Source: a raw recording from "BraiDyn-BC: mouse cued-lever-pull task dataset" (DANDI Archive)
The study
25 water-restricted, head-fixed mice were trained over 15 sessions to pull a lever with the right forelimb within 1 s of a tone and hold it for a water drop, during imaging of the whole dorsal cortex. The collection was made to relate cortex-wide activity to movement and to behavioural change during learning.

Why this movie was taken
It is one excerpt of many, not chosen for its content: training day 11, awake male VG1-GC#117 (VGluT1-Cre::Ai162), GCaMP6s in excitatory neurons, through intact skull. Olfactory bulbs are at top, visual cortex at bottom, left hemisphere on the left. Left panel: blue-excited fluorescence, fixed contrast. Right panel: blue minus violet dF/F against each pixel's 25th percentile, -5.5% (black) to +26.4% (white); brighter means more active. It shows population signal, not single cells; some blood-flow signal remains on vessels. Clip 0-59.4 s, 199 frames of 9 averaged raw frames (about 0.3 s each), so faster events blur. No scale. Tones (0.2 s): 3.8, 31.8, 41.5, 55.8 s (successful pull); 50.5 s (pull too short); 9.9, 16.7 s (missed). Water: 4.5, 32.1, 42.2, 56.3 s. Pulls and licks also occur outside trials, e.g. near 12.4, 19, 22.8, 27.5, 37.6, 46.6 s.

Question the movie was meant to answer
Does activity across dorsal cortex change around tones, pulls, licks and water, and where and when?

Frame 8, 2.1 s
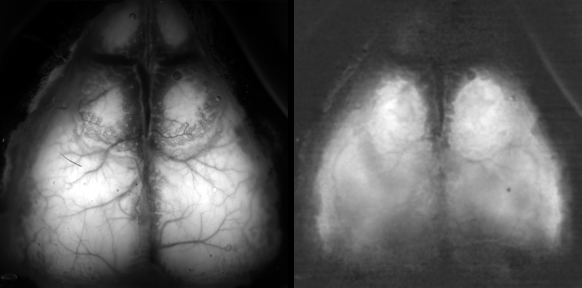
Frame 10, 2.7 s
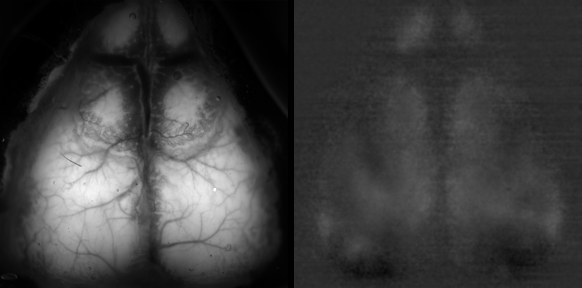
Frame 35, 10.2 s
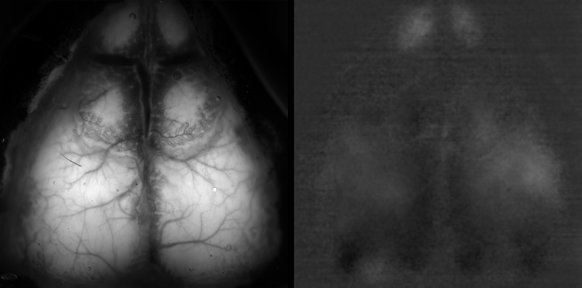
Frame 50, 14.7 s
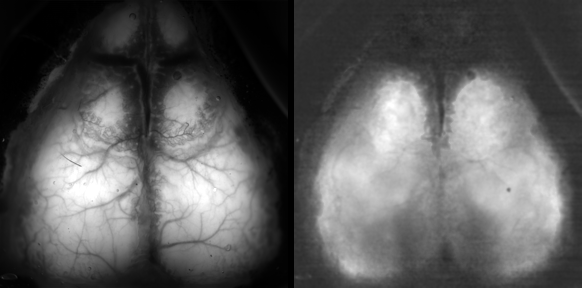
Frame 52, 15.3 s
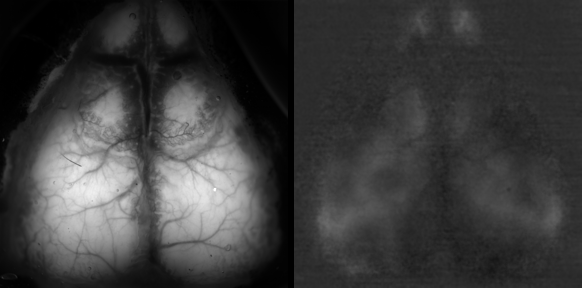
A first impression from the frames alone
Brief, bilateral frontal-led bursts recur without recorded movement and end faster than the sensor usually allows. Seen: at 2.1, 14.7 and 16.8 s both frontal areas and lateral cortex go to near the top of the scale in one or two frames. By the notes they lose half or more of it in about 0.3 s, with no pull or lick and almost no load-sensor signal. 33.9 s has the same shape but follows a tiny lever deflection. The 15.0 and 15.3 s frames show the second burst collapsing across all areas together. Established: GCaMP6s transients usually take longer to halve, and the notes cite interictal-like events with this frontal, bilateral distribution in other GCaMP6 lines. Inference: either a hypersynchronous discharge in this VGluT1-Cre::Ai162 mouse, or a real volley tied to whisking or a facial twitch. If it is a discharge, it would contaminate motor-area averages across the collection.

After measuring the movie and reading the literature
Brief both-sided frontal flashes in trained mouse cortex
Five times in one minute the front and sides of both halves of this mouse's cortex lit up strongly for about half a second, mostly without a recorded lever pull or lick, and similar flashes occur in three other mice; without face video or electrical recordings their cause is untested, and small unrecorded movements, startle responses or abnormal synchronized discharges all remain possible.

The causes were not testable here: there was no face video, violet trace, full-rate data or field potential. What can be said is what the cortex did.

In mouse VG1-GC#117 on day 11, frontal motor and lateral cortex of both sides rose to 21-23% dF/F in one or two 0.3 s frames at 2.1, 14.7, 16.8 and 33.9 s (4 of 4 named bursts) and lost half or more in the next frame. They are in the blue channel alone and spare the olfactory bulbs. Averaging cannot have made the fast fall if GCaMP6s halves in about 0.55 s, an assumed value: simulation then leaves at least 0.69 of the peak in the next frame, against 0.35-0.55 seen.

The description needs amending. There is a fifth burst at 18.6 s, just before licking and a pull; the one at 16.8 s follows a missed tone; only two of five are clear of recorded events. Visual cortex was bright before two of them, and has brief flashes of its own.

By the same threshold there are 12 such bursts in six clips: five here, two in each of three other mice, one at a pull in this mouse on day 6, none on day 1.

The nearest published result is Steinmetz et al. (PMC5604087): brief, large, antero-lateral discharges in some GCaMP6 lines. Ai162 was not in its tables. The source paper says that its animals showed no such activity (the supporting figure was not available). The test used by Steinmetz, a separate cluster of tall narrow peaks, does not come out here: widths of tall peaks run from 0.46 s to above 1.5 s without a clear gap when clips are pooled. Bursts are as tall as the two largest pull-linked peaks, not taller.

A physiological reading fits somewhat better. The burst maps resemble those two pull-linked peaks (r 0.4-1.0), though these could be discharges too. Four of 12 bursts lie near a tone, against 1.0 expected (p about 0.01), but eight do not, 21 of 25 missed tones evoke nothing large, one of the four starts before its tone, and stricter choices give p = 0.03-0.33. The link is a hint. Mice do twitch spontaneously and to tones (PMC13326863), but no twitch was measured here, and coupling to pulls and licks was not significant.

Small image shifts at the bursts are not evidence of movement: their sign follows the activity pattern, as expected if registration on blue frames follows brightness.

I put a physiological twitch, orienting or abandoned-movement event at about 50%, an interictal-like discharge at 25%, unlinked spontaneous activity at 23% and artefact at 2%.

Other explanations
(A) Interictal-like hypersynchronous discharge, about 25%. For: large, brief, bilateral, antero-lateral, as in PMC5604087; maps of 2.1, 14.7, 16.8 s correlate about 0.9; fall faster than a 0.55 s half-decay would give. Against: the prominence/width test does not give a separate cluster: tall peaks in the main clip have widths 0.46, 0.47, 0.58, 0.65, 0.85, 1.22, 1.22 s (n = 7), and pooled over six clips widths run without a clear gap from 0.46 to above 1.5 s; height equals pull-linked peaks; maps vary over all bursts (r 0.0-1.0); 5 in 59 s (0.08/s) and uneven spacing, below the more than 0.1 Hz of PMC5604087; visual cortex flashes on its own too; not seen as an isolated event in the same mouse on days 1 and 6; the authors report none. Not excluded: such events can be triggered or can precede movement.
(B) Spontaneous cortical activity with no movement or tone behind it, about 23%. For: 8 of 12 bursts have no tone near them and pull coupling is not significant. Against: nothing measured here; not separable without video.
(C) Artefact, about 2%. See tried_and_rejected.
(D) Decay faster than usual for GCaMP6s: supported in the four bursts under a single-volley model, but undershoot and blood-flow effects are not modelled and the sensor value was not read from a paper; visual flashes do the same, so it does not point to a discharge.

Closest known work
Nearest: PMC5604087 (opened), Steinmetz et al. 2017. Same: large, brief, bilateral, antero-lateral flashes. Differs: matching LFP and a separate prominence/width cluster there, neither here; Ai162 not in its tables; Slc17a7-Cre;Camk2a-tTA;Ai93 1/5 mice, Slc17a7-Cre;Ai95 0/7. Left as new: brief bursts of this shape counted in 4 of 4 VGluT1-Cre::Ai162 mice sampled (one only 13-16%), cause untested.
PMC13326863 (opened, passages): spontaneous and tone-triggered whisker/body twitches. Differs: auditory cortex cells, no frontal wide-field map; twitches not measured here.
PMC12307678 (opened): source paper, above.
PMC8060029 (opened, passages): GCaMP6s cell kinetics; no decay number found in what I read.
PMC5196025 (abstract only): whisker motor cortex at movement initiation.
PMC13738511 (opened, short record only): no match for search words.
Daigle et al. 2018: PMC6086366 tried, not in the collection.

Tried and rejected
Residual image shift as a sign of movement: steps at bursts sat at a median 96th percentile and brightness changes alone, simulated, gave smaller shifts. But vertical sign was positive in 11 of 11 frontal bursts and negative in 12 of 12 visual flashes tested, so registration following blue brightness is the simpler reading; not tested on unregistered data. A 0.2 px shift would change frontal dF/F by about 0.3-0.5%, too little to make a 20% burst.
Lamp flicker: bulbs do not follow and the pattern is regional. Visual cortex is not a control, since it is also bright at 14.7 and 18.6 s.
Violet subtraction: bursts are in blue alone. 
Projection, averaging, excerpting: 9-frame averaging limits width (FWHM near 0.46 s is close to the limit) and can merge events, but would lower a burst, not create it; percentile baseline sets the zero, not the shape. One minute per session leaves rates and the absence on days 1 and 6 weak.

